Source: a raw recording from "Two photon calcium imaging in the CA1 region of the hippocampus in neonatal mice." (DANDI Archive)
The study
The authors image CA1 in awake, head-fixed mouse pups 5 to 12 days old, in most sessions recording spontaneous movements too. They ask how the activity of pyramidal cells and inhibitory interneurons relates to the pup's own movements, and whether that changes with age.

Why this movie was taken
It is one recording of many in that collection, not chosen for what it shows, and may be uneventful. Wild-type pup, postnatal day 8, spontaneous activity, no stimulus; CA1 pyramidal cell layer. GCaMP6s (grey, brighter when calcium rises) was virally expressed in both pyramidal cells and interneurons; no marker separates them. One panel, 1 µm per pixel (nominal), about 336 x 348 µm after trimming. Clip 0 to 59.5 s, 215 frames about 0.28 s apart, each averaging 3 raw frames, so faster changes are blurred. It is a short excerpt (raw frames 927-1571 of 12500), motion-corrected by the authors, lightly smoothed, with fixed contrast and no bleaching correction. Recorded movements: long at 0.0 and 39.7-48.3 s; unclassified at 7.9-9.5 and 22.3-24.2 s. Movements can shift the focal plane, which may also change brightness. The picture may be rotated or mirrored.

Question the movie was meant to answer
Which cells change in calcium signal, when, and is there any relation in time to the pup's movements?

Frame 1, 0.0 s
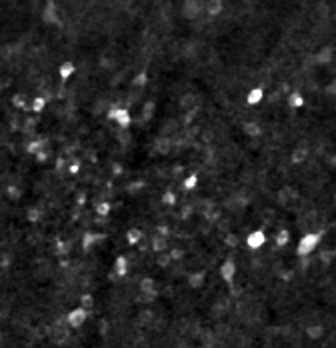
This is a network of CA1 neurons still wiring itself, with densely packed glutamatergic pyramidal cells and sparser GABAergic interneurons, both carrying GCaMP6s. When a neuron fires, calcium enters through voltage-gated channels and the sensor brightens, then fades over a second or more, so closely spaced spikes merge into one transient. In other work on neonatal rodents, twitches and longer movements send sensory feedback to the hippocampus and are often followed by bursts of CA1 activity. Toward the second postnatal week, growing perisomatic inhibition weakens this link and movement is followed instead by reduced activity. At day 8 this pup sits near that transition, so the recording asks which cells fire and whether they do so around movements.

Now most somata are dim, many of them rings because the sensor is largely kept out of the nucleus, while a scattered minority are very bright. A long movement is marked at this moment, so some may be responding to it, but one frame cannot separate raised calcium from strong expression or filled nuclei. A few larger somata with thick tapering processes, such as the elongated bright one, are possibly interneurons, though shape alone does not prove it. Later dimming or brightening will tell.

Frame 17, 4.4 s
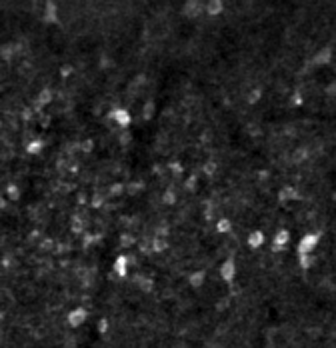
Several neurons are coming down from calcium transients that began before the clip, while a different set starts to fire and forms a weak, loose episode. The compact bright somata in the upper part and centre fade gradually over about 3-4 s, as expected when calcium is cleared and GCaMP6s slowly releases it. The round cell left of the elongated neuron stays saturated until about 2 s, then dims to a ring. Much of its brightness was therefore activity, not a permanently filled nucleus.

The new risers are staggered: a few central somata and the ring-shaped cell beside the elongated neuron brighten at 2-3 s, a small cell near the lower edge by about 3 s, and by 4.4 s many faint rings across the left half and centre. The signal between cells climbs slowly with them, so this is weak, asynchronous recruitment of many cells, with no movement marked. The fading group may have fired around the movement at the start, but its onset was not recorded. Several large neurons, including the elongated one, stay bright throughout, arguing against a large focal shift, though a small one could explain some exchanges between adjacent cells.

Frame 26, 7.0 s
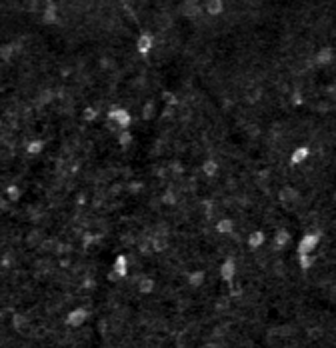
Individual neurons keep firing one after another rather than as a population, while the earlier active set continues to decay. The oval soma near the right edge goes from a faint ring at 5.6 s to very bright by 6.1 s and holds through 7.0 s. This fast rise and slow persistence suggest a short burst of spikes, and its neighbours hold steady or dim, so a focal shift is unlikely. A central ring-shaped cell rises more modestly at about the same time.

By 7.0 s an isolated soma near the top edge has lit up together with a thin process, probably a dendrite into which spikes carried calcium. A small ring left of the bright upper pair also becomes clear at 6.7-7.0 s. The small cell near the lower edge and the ring beside the elongated neuron fade, as do many central cells.

No movement is marked yet; the next starts at 7.9 s, so these onsets precede it and cannot be responses to it.

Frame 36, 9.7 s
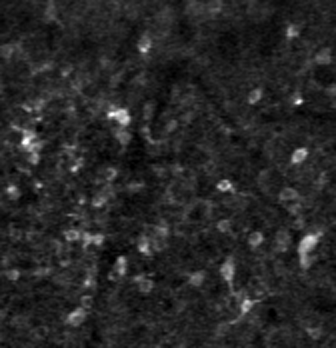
CA1 neurons and processes brighten broadly from about 8.9 s, roughly 1 s after the start of the movement marked at 7.9-9.5 s, the first here whose onset and aftermath are both visible. Recruitment is staggered: a small spot and a ring-shaped soma left of centre appear by 8.3 s, a ring in the lower left by 8.9 s, and a cluster near the left edge builds from 8.9 s. By 9.7 s fine processes and puncta around that cluster are bright too, along with a ring-shaped soma right of centre and a branched, possibly interneuronal cell just below the upright, spindle-shaped neuron. The diffuse signal between cells rises with them.

This timing fits sensory feedback driving a loose burst, but one episode cannot establish that. The movement also displaces the layer: at 8.1-8.6 s even the large, usually steady neurons and the ring at the top edge dim and soften, and they recover only partly by 9.7 s. Some of the later brightening is therefore refocusing, and several rings that vanish or appear may simply have left or entered the plane. Brightness that now decays like a calcium transient would favour firing. The top-edge soma is already fading.

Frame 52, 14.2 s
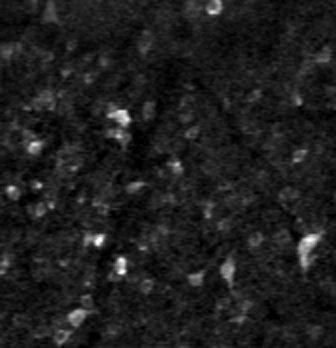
Three somata in the left half, about 40-60 µm apart, fire almost together just as the movement ends, then clear their calcium separately. The right-hand one is already rising at 9.7 s, and all three are bright by 10.0 s, about 0.5 s after the movement ended. The central one fades almost to background by 14.2 s and the left one dims more slowly. This sharp rise and graded decay favours spiking over a focal shift. Shared input, perhaps movement feedback, could explain their near-synchrony, but so could chance.

The third soma, the right member of a close pair, dims until 13.3 s and rebrightens by 14.2 s, which suggests a second burst with no movement marked. A ring-shaped soma at the top edge brightens abruptly at 12.8-13.1 s and a cell below the pair by 13.3 s, too late to link confidently to the movement.

The left-edge puncta and processes give way to one compact soma between 11.1 and 12.0 s, while the branched cell changes outline. A small focal shift therefore probably contributed to that earlier local "burst".

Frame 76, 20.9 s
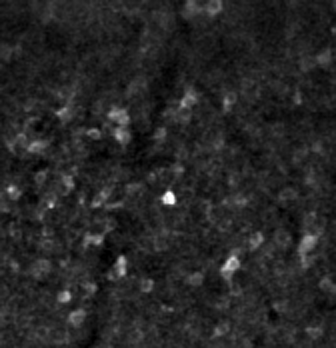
The network falls nearly quiet, then many cells become active again before the next marked movement. From 14.2 to about 18 s, calcium clears from most earlier-active somata, including the upper-left cluster and the close pair, with few new onsets, such as the ring between the two large lower-right neurons at 15-16 s. The large tapering neuron near the right edge also dims, so some of its brightness was probably raised calcium.

An upper-central soma lights up by 18.6 s, then a central one goes from background to saturation by 19.7 s and stays bright, an abrupt onset that suggests a strong spike burst. Several left-half rings appear by 19.7 s and more by 20.9 s, with a lower-left soma and a bright ring over or beside the spindle-shaped neuron.

This staggered recruitment suggests internally generated, shared drive. It cannot be feedback from the movement at 22.3 s, although unrecorded twitches or a slight focal shift could contribute to the faint rings.

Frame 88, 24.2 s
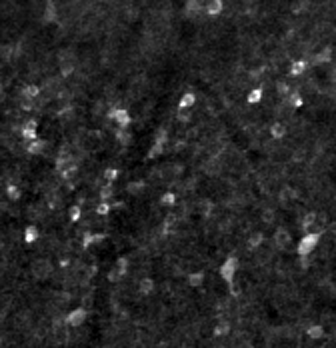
CA1 recruitment reaches its peak just before the movement at 22.3-24.2 s and then continues cell by cell through it, so the movement falls on a network already active. The diffuse signal, climbing since the quiet spell, tops out at 22.0-22.2 s and slips slightly while the pup moves. A ring-shaped soma just above the large tapering right-edge neuron fires by 21.4 s and a soma near the upper right by 22.0 s, too early to be movement feedback. A lower-left soma is bright by 22.5 s, too close to movement onset to order confidently.

Further compact somata then rise: a left-half ring by 23.1 s, two neighbours by 23.6 and 24.2 s, and upper-right and left-edge cells by 24.2 s. Sensory feedback could drive these later onsets, but continuing internal drive explains them too. Neither produces a single synchronous burst.

The saturated central soma dims over about 2 s, consistent with calcium clearance. The tapering and spindle-shaped neurons regain fuller outlines, from renewed firing or a small focal shift. Sharp onsets beside steady cells suggest that much of the recruitment is real.

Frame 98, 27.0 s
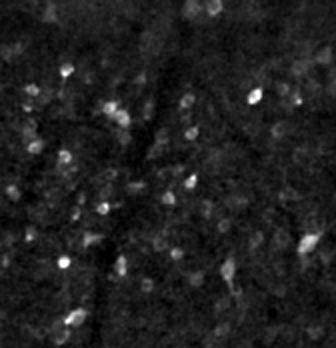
CA1 firing continues after the movement ends at 24.2 s, with new neurons joining over about 2.5 s while earlier ones clear their calcium. An upper-left soma and a left-half ring rise by 24.7 s, and a soma near the centre brightens from 24.7 to 25.6 s. A lower-central cell lights up by 25.0 s and is already fading by 27.0 s. The lower-left round soma goes from a dim spot at 25.0 s to saturation by 26.1 s and holds, suggesting a strong spike burst. Another central soma climbs to a peak around 26.4 s, and the left member of the close pair is brighter by 27.0 s.

The left-edge cell that rose at 24.2 s and the upper-right one from 22 s dim, but the upper-right oval soma that rose at 24.2 s stays saturated, so its calcium entry was large or continuing. The large tapering neuron keeps its outline, so these exchanges mostly look like firing rather than refocusing.

Movement feedback may have helped recruit the earliest cells, but recruitment had begun before it. The diffuse signal declines steadily after about 25 s, so population drive is waning, yet isolated strong onsets persist. Any inhibition triggered here was too weak or too selective to stop them at once.

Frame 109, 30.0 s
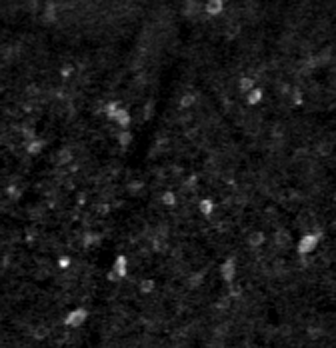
The active episode is winding down: fewer CA1 neurons join, and most of those recruited around the last movement clear their calcium. The upper-left soma, several left-half rings and two of the central somata fade over about 2-3 s, each at its own pace, while the lower-left round soma and the bright upper-right oval one decline more slowly. The large tapering neuron stays bright, so this is mostly sensor decay after firing stops, although a slight focal shift could deepen the dimming.

The few new onsets are isolated. A lower-central ring brightens at 27.5 s and soon fades, and a ring beside the upper-right oval soma appears by 28.1 s and persists. A soma right of centre jumps from a faint ring at 28.4 s to bright by 28.9 s, then dims slowly, fitting a short spike burst. A narrow, upright soma in the lower left brightens by 29.5-30.0 s.

No movement is marked here. The lull could reflect delayed inhibition or simply fading shared drive; a similar quiet spell came earlier, at 14-18 s.

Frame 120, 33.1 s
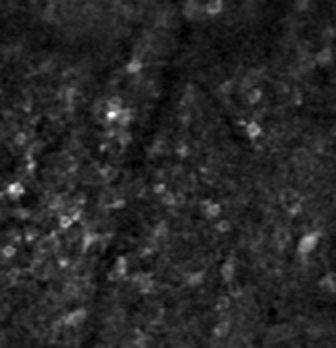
The lull ends in a burst-like recruitment of CA1 neurons, the most nearly synchronous event so far, with no movement marked. Until about 31.7 s, activity stays sparse: a left-half soma rises by 30.6 s, peaks around 31.1 s and then fades, while a small compact soma just below the left member of the upper close pair brightens by 31.1 s and stays bright. A few left-edge cells and a small central cell join by 32.0 s.

Between 32.5 and 33.1 s, many ring-shaped somata appear together, mainly in the left half but also right of centre, and the tissue between them brightens. That diffuse rise probably reflects calcium in dendrites and axons, as expected from shared synaptic drive. The next marked movement is 6.6 s away, so this looks internally generated, though an unrecorded twitch is possible.

The large lower-left neuron loses contrast and changes its outline slightly at the same moment, so a small focal shift may contribute, but the structures at the top edge stay unchanged. Gradual, cell-specific decay would support firing.

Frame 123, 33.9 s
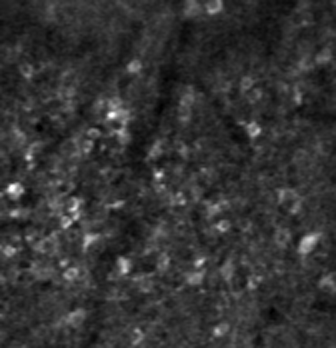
The burst keeps spreading: CA1 neurons are still being recruited more than a second after it began, and the diffuse signal between them climbs to its highest level so far, so this is a field-wide but rolling event rather than a single synchronous volley. A left-half ring and a small central soma appear by 33.4 s, and the central one brightens further by 33.6 s. By then a ring touching the bright left-half pair is strong, and a compact cell just above a larger lower-central soma has joined. Two more left-half rings become clear only at 33.9 s, while a cell near the lower edge, right of centre, has brightened since 33.1 s.

Such staggering suggests that shared excitatory drive, probably with local recurrent input, brings cells to threshold at different times. No movement is marked for another 5.8 s.

The large tapering neuron and the spindle-shaped one keep their outlines, though the brighter tissue around them lowers their contrast. The brief dimming of all landmarks that accompanied the 7.9 s movement is absent, which makes a large unmarked movement unlikely. Slight refocusing may still account for some exchanges among thin rings. Most new cells have not yet had time to show decay, the test proposed earlier.

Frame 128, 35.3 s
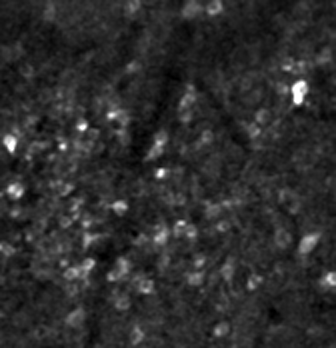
CA1 recruitment moves on to new neurons while the earliest participants in the burst start to clear their calcium. The diffuse signal peaks at about 34.2 s and then falls, although single cells still fire. A compact upper-left soma fires by 34.2 s, and a left-edge one goes from background to saturation by 34.5 s. Two adjacent lower-central cells follow at 34.5-34.8 s. A soma in the upper right is a ring at 34.8 s and saturated by 35.0 s, with a thin process, probably a dendrite, briefly visible. A right-edge cell joins at 35.0 s and a lower-central ring by 35.3 s. The small central soma dims, then rebrightens at 35.0 s, suggesting a second burst.

The touching left-half rings and surrounding diffuse signal fade gradually, partly meeting the decay test and favouring firing. The spindle-shaped neuron keeps its soma outline, although the thin processes below it change, so slight refocusing may contribute. A thin left-half streak fills into a soma, from firing or a small focal change. The nearest marked movement is still 4.4 s ahead, so it cannot have triggered these onsets; staggered internal drive remains likelier.

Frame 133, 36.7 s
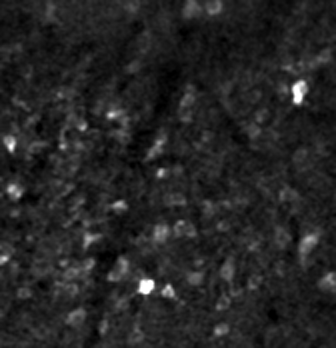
The burst is ending across most of CA1, with only a few neurons still being recruited, 3 s before the next marked movement. The lower-central ring that joined at 35.3 s brightens sharply by 35.6 s and saturates by 35.9 s, its dark nuclear centre lost in the glare and fine processes showing beside it. It holds through 36.7 s, suggesting a strong spike burst. Its right-hand neighbour emerges at 36.1 s and is bright by 36.4-36.7 s; shared input or a local connection could explain this sequence, but so could chance. A left-edge soma brightens at about 36.1 s.

The compact upper-left somata, the small central cell, the right-edge cell and the touching left-half rings dim at different rates, as does the diffuse signal, further supporting firing followed by calcium clearance. The upper-right soma stays saturated, probably from large or continuing calcium entry. Small outline changes in the tapering and elongated neurons still allow slight refocusing.

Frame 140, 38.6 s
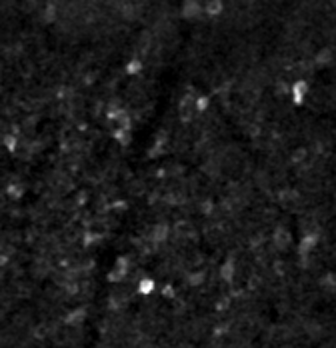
CA1 settles into another lull as calcium clears from most burst participants, and only isolated neurons fire in the last seconds before the movement at 39.7 s. The lower member of the upper-left cluster brightens abruptly at 37.3 s and then fades only slightly, while a small ring above and to its left rises at 37.0-37.3 s and is already dimming by 38.1 s. Two upper somata roughly 80 µm apart then fire almost together: the right one starts by 37.8 s, and both are bright by 38.1 s. A thin process beside the right one becomes visible at the same time, probably its dendrite filling with calcium. Shared input could pair them, but so could chance. Both precede the marked movement by about 1.6 s, so feedback from it cannot explain them.

The lower-central ring stays very bright, suggesting continued or especially strong firing, while its right-hand neighbour dims. The upper-right soma's glare recedes, exposing a ring beside a brighter body, possibly two touching cells. The tapering and elongated neurons also dim, so slight refocusing may add to the decay.

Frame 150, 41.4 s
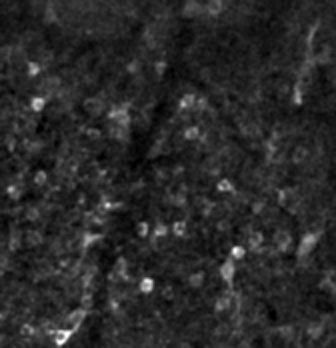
CA1 neurons fire in a broad burst that starts about 1 s into the long movement that began at 39.7 s, ending the lull. One ring-shaped soma, below and right of centre, fires by 39.2 s, too early to be feedback from it. The network otherwise stays quiet until about 40.6 s. By 40.9 s two upper-left somata, a central ring and a soma touching an upright, tapering neuron appear; by 41.4 s they brighten, two neighbours complete a central row of three, and further rings light up across the layer while the tissue between them brightens.

The lag is close to that seen after the 7.9 s movement began, which strengthens the case for sensory feedback recruiting local circuits. Still, two matching lags could be coincidence, and the 33 s burst arose with no movement marked.

The pup's movement clearly shifts the focal plane too: the landmarks dim briefly at 40.3-40.6 s, near the upper right a ring disappears while a long process comes into view, and a triangular soma with a thick process emerges at the lower left, possibly an interneuron. The lower-central soma remains steady in position and only dims, so many compact onsets elsewhere are probably real firing. Their later decay will test this.

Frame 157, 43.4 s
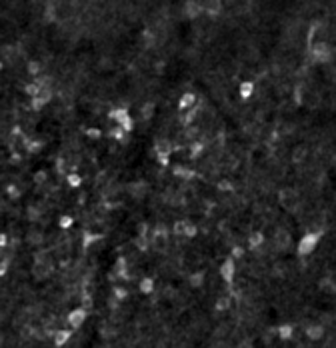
CA1 neurons keep joining the burst 2-3 s into the movement while its first participants dim, so the recruitment is again a rolling sequence. A left-half ring emerges by 41.7 s and is very bright by 42.0 s. A compact soma below it goes from near background to bright by 42.3 s, when members of the upper-left cluster also brighten. Their branched neighbour holds steady, so these onsets look like spike bursts. An upper soma right of centre fires by 42.8 s with a thin process, probably its dendrite.

Sustained movement feedback could supply this drive, but the slow spread also resembles the burst at 33 s, when no movement was marked.

Between 42.3 and 42.8 s the focal plane probably shifts: the two upper-left somata give way to overlapping outlines, a fourth ring joins the central row, and the right-edge tapering neuron fills out. The first participants' dimming is therefore only weak evidence of calcium clearance. The lower-central soma, which stays in place, fades more convincingly.

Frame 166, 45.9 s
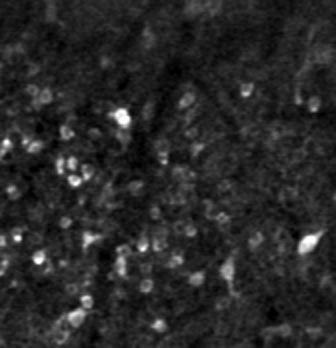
CA1 fires a second, smaller wave about 4.5-5 s into the movement, mostly in the left half, while several large neurons climb to high calcium signals. The wave is brief: many onsets fall at 44.2-44.5 s and the field signal, which had been dropping, steps up again. Beside the still-bright left-half ring, one neighbour goes from near background at 43.9 s to bright by 44.2 s, while the soma left of it also brightens; a fourth joins the group by 45.9 s. Shared input could explain this local grouping. A lower-left soma climbs from a faint ring to near saturation between 43.9 and 45.9 s, suggesting repeated spiking. A soma near the lower edge is bright by 45.6 s, and a small left-side cell by 45.9 s.

The compact soma that fired at 42.3 s fades smoothly in place, which meets the decay test. Meanwhile the large upper-left soma saturates and the triangular and right-edge tapering neurons brighten over seconds, as sustained firing would do. The focal plane is unsteady at 43.7-45.8 s and a lower-right soma becomes an elongated outline, so part of both changes may be refocusing.

Sustained feedback could support this activity. Any movement-related inhibition has not silenced the layer.

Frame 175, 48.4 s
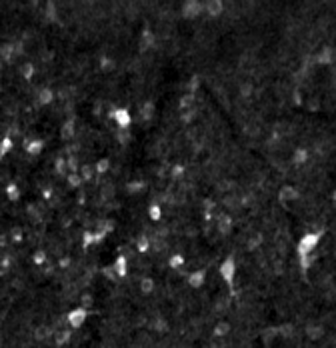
CA1 divides into two behaviours as the long movement ends at 48.3 s: most small cells recruited mid-movement clear their calcium, while several large neurons hold high signals. The four-cell left-half group dims together in place over about 2 s, keeping its ring outlines, so its earlier brightness was largely firing. The lower-edge soma, the upper-right soma and the lower-left soma that had climbed also fade. The tapering, spindle-shaped and large upper-left neurons instead reach their brightest or stay there. Sustained firing during movement is one explanation, and some could be interneurons, but shape alone does not identify them.

A small left-half cell and an upper-left soma appear by 47.3 s. The clearest new event is a central ring that starts rising at about 47.3 s and is very bright by 47.8 s, suggesting a spike burst. A ring beside the fading group joins by 48.4 s.

Between 46.2 and 46.7 s, the triangular neuron gains an extension leading to a ring and the tapering neuron a lower process, so the focal plane probably shifted again and may add to the large neurons' brightness.

Waning feedback, adaptation or inhibition could explain the small cells' decline. Whether the network falls silent after movement can only be judged from here on.

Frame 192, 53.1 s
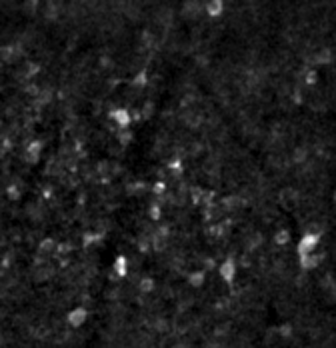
CA1 falls nearly quiet for about 2-3 s after the long movement, then starts recruiting neurons again with no movement marked. Until 50.6 s new onsets are scarce, and the four-cell group and the lower-left and lower-central somata fade. The central ring that fired at 47.8 s stays very bright through 49.2 s, then dims smoothly in place by 52.3 s, as expected of calcium clearance. The large tapering and spindle-shaped neurons stay bright to about 51 s, outlasting the movement, and then begin a slow decline.

A ring at the top edge ends the lull by 51.4 s, followed by 52.3 s by a compact central soma and a ring beside the large tapering neuron. By 53.1 s another central soma, two lower-left rings and a group right of centre have brightened, along with an upper soma showing thin processes, probably dendrites.

The lull could reflect post-movement inhibition, and lasting activity in large neurons would fit that if they are interneurons, which is not shown. Similar lulls occurred without movement, so fading shared drive explains it equally well. The renewed activity looks internally generated. The upper-right process gives way to a ring, so slight refocusing may contribute to some of the latest onsets.

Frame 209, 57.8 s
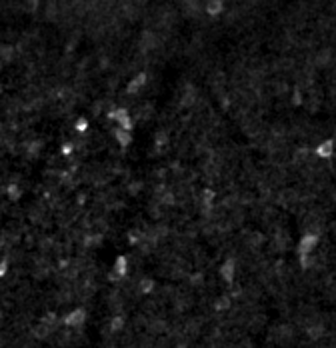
CA1's renewed, movement-free episode is brief: most of its participants clear their calcium within about 3 s, and only isolated neurons then fire. The central somata bright at 53.1 s and the group right of centre dim at their own rates, largely in place, which supports real firing. A few late recruits join first: by 53.9 s a small left-half spot and a cell beside the upper-left cluster, and by 54.8 s a ring above the bright lower-central soma and another near the lower edge.

Two compact left-half somata about 30 µm apart then reach saturation in turn, by 56.2 and 57.0 s, suggesting strong spike bursts. Shared input could link them, but so could chance.

The upper soma loses its processes and becomes a two-part outline by 57.8 s, so slight refocusing probably contributes, and its "dendrites" at 53.1 s may partly have reflected focus. The left-edge and right-edge cells that appear by 57.0 and 57.8 s are therefore ambiguous. This rise and fall without marked movement again points to internal drive, and weakens the case that the earlier lull required movement-triggered inhibition.

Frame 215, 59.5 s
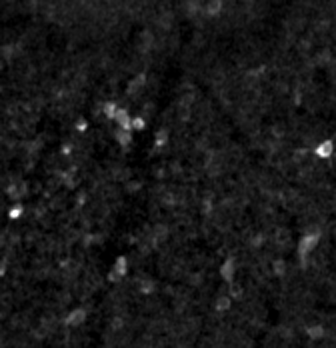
CA1 begins another small round of recruitment about 11 s after the last marked movement ended. Meanwhile, the two compact left-half somata that fired in turn clear their calcium smoothly in place, supporting real spike bursts. A member of the upper-left cluster and a small soma right of the cluster rise by 58.9 s, and a ring touching the cluster appears by 59.2 s. Their large cluster neighbours hold steady, so local firing is likelier than refocusing; shared input could explain the grouping. A left-edge soma goes from background to saturation between 58.9 and 59.5 s, suggesting a strong burst. The right-edge ring brightens in place and persists, making its earlier onset more likely real activity.

Across the clip, neurons fire in staggered episodes separated by lulls, both around movements and without them. Movement feedback or inhibition may contribute, but four movements, some with focal shifts, cannot establish a consistent link.

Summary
In this day-8 CA1 network, GCaMP6s reports spiking as calcium that rises fast and typically falls by half within about 1.5-3 s. Neurons fire in staggered, rolling episodes separated by lulls, and the active set keeps changing. Cells active at the start fade by about 4 s while a weak, asynchronous episode builds at 2-5 s. Broad recruitment begins at about 8.9 s, during the 7.9-9.5 s movement, and three somata are bright together by 10.0 s. After a quiet spell at 14-18 s, recruitment resumes at about 18.5 s, peaks at 22.0-22.2 s, just before the 22.3-24.2 s movement, and continues to about 27 s. The strongest, most nearly synchronous burst starts at 32.5-33.1 s, without marked movement, peaks at about 34.2 s and spreads until about 36 s. Another begins at 40.6-40.9 s, during the long movement, with a second wave at 44.2-44.5 s, and thins out by 48 s; large neurons climb meanwhile and stay bright to about 50 s. After a lull to about 51 s, a brief episode peaks near 53 s and a small round starts at 58.9 s. Shared excitatory drive probably paces these episodes, but its source is not visible.

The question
Partly answered. Many scattered somata change, mostly compact or ring-shaped ones, and their onsets can be timed. Their link to movement remains unresolved. Recruitment starts about 1 s after the onset of the movements at 7.9-9.5 and 39.7-48.3 s (8.9-10.0 and 40.6-41.4 s), which fits sensory feedback. But recruitment preceded and peaked before the 22.3 s movement (18.6-22.0 s), and strong episodes arose without any marked movement (33.1-35.3 and 52.3-53.1 s). Inconsistent responses do not rule out feedback: in neonatal rats, direct somatosensory stimulation evoked hippocampal responses in only about a third of trials (PMC10217913). The lull at 48.4-51 s could reflect inhibition after movement, but lulls at 14-18 and 28-32 s look similar. Focal shifts, clearest at 8.1-8.6 and 40.3-45.8 s, confound some changes just where movement matters. Cell types remain unidentified, and the response to the movement at 0.0 s lacks a baseline.

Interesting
1. After the weak first one, episodes peak at about 10, 22, 34, 42 and 53 s, 8-12 s apart, with or without marked movement. Recordings from other pups aged 7 and 8 days in this collection also wax and wane, with episodes starting before, after or without marked movements. They could be immature network events, such as those accompanying early sharp waves or giant depolarizing potentials. Confidence is moderate for recurrence and low for mechanism. Longer event-rate analysis with hippocampal field recordings and sensitive twitch detection would test this.

2. Neighbouring somata sometimes share activity: the left-half group of four, recruited at 42-46 s, dims together by 48.4 s, and cells around the upper-left cluster rise at about 59 s. They could share inputs, gap junctions or lineage. Confidence is low, because surrounding signal and chance could contribute. Neuropil-corrected, distance-dependent correlations against shuffled data, then paired recordings, would test this.

3. Several large neurons, some with thick processes, change slowly and together. The right-edge tapering and large upper-left cells are dim at about 40 s, climb through the long movement, stay bright at about 46-50 s and fade by 58 s; they are also bright at the start, around the earlier long movement. They could be interneurons that fire persistently during long movements. Focus, which changes over the same period, and uncorrected bleaching add uncertainty, so confidence is low to moderate. A GABAergic marker, a calcium-insensitive reference fluorophore and averaging over many long movements would separate these possibilities.

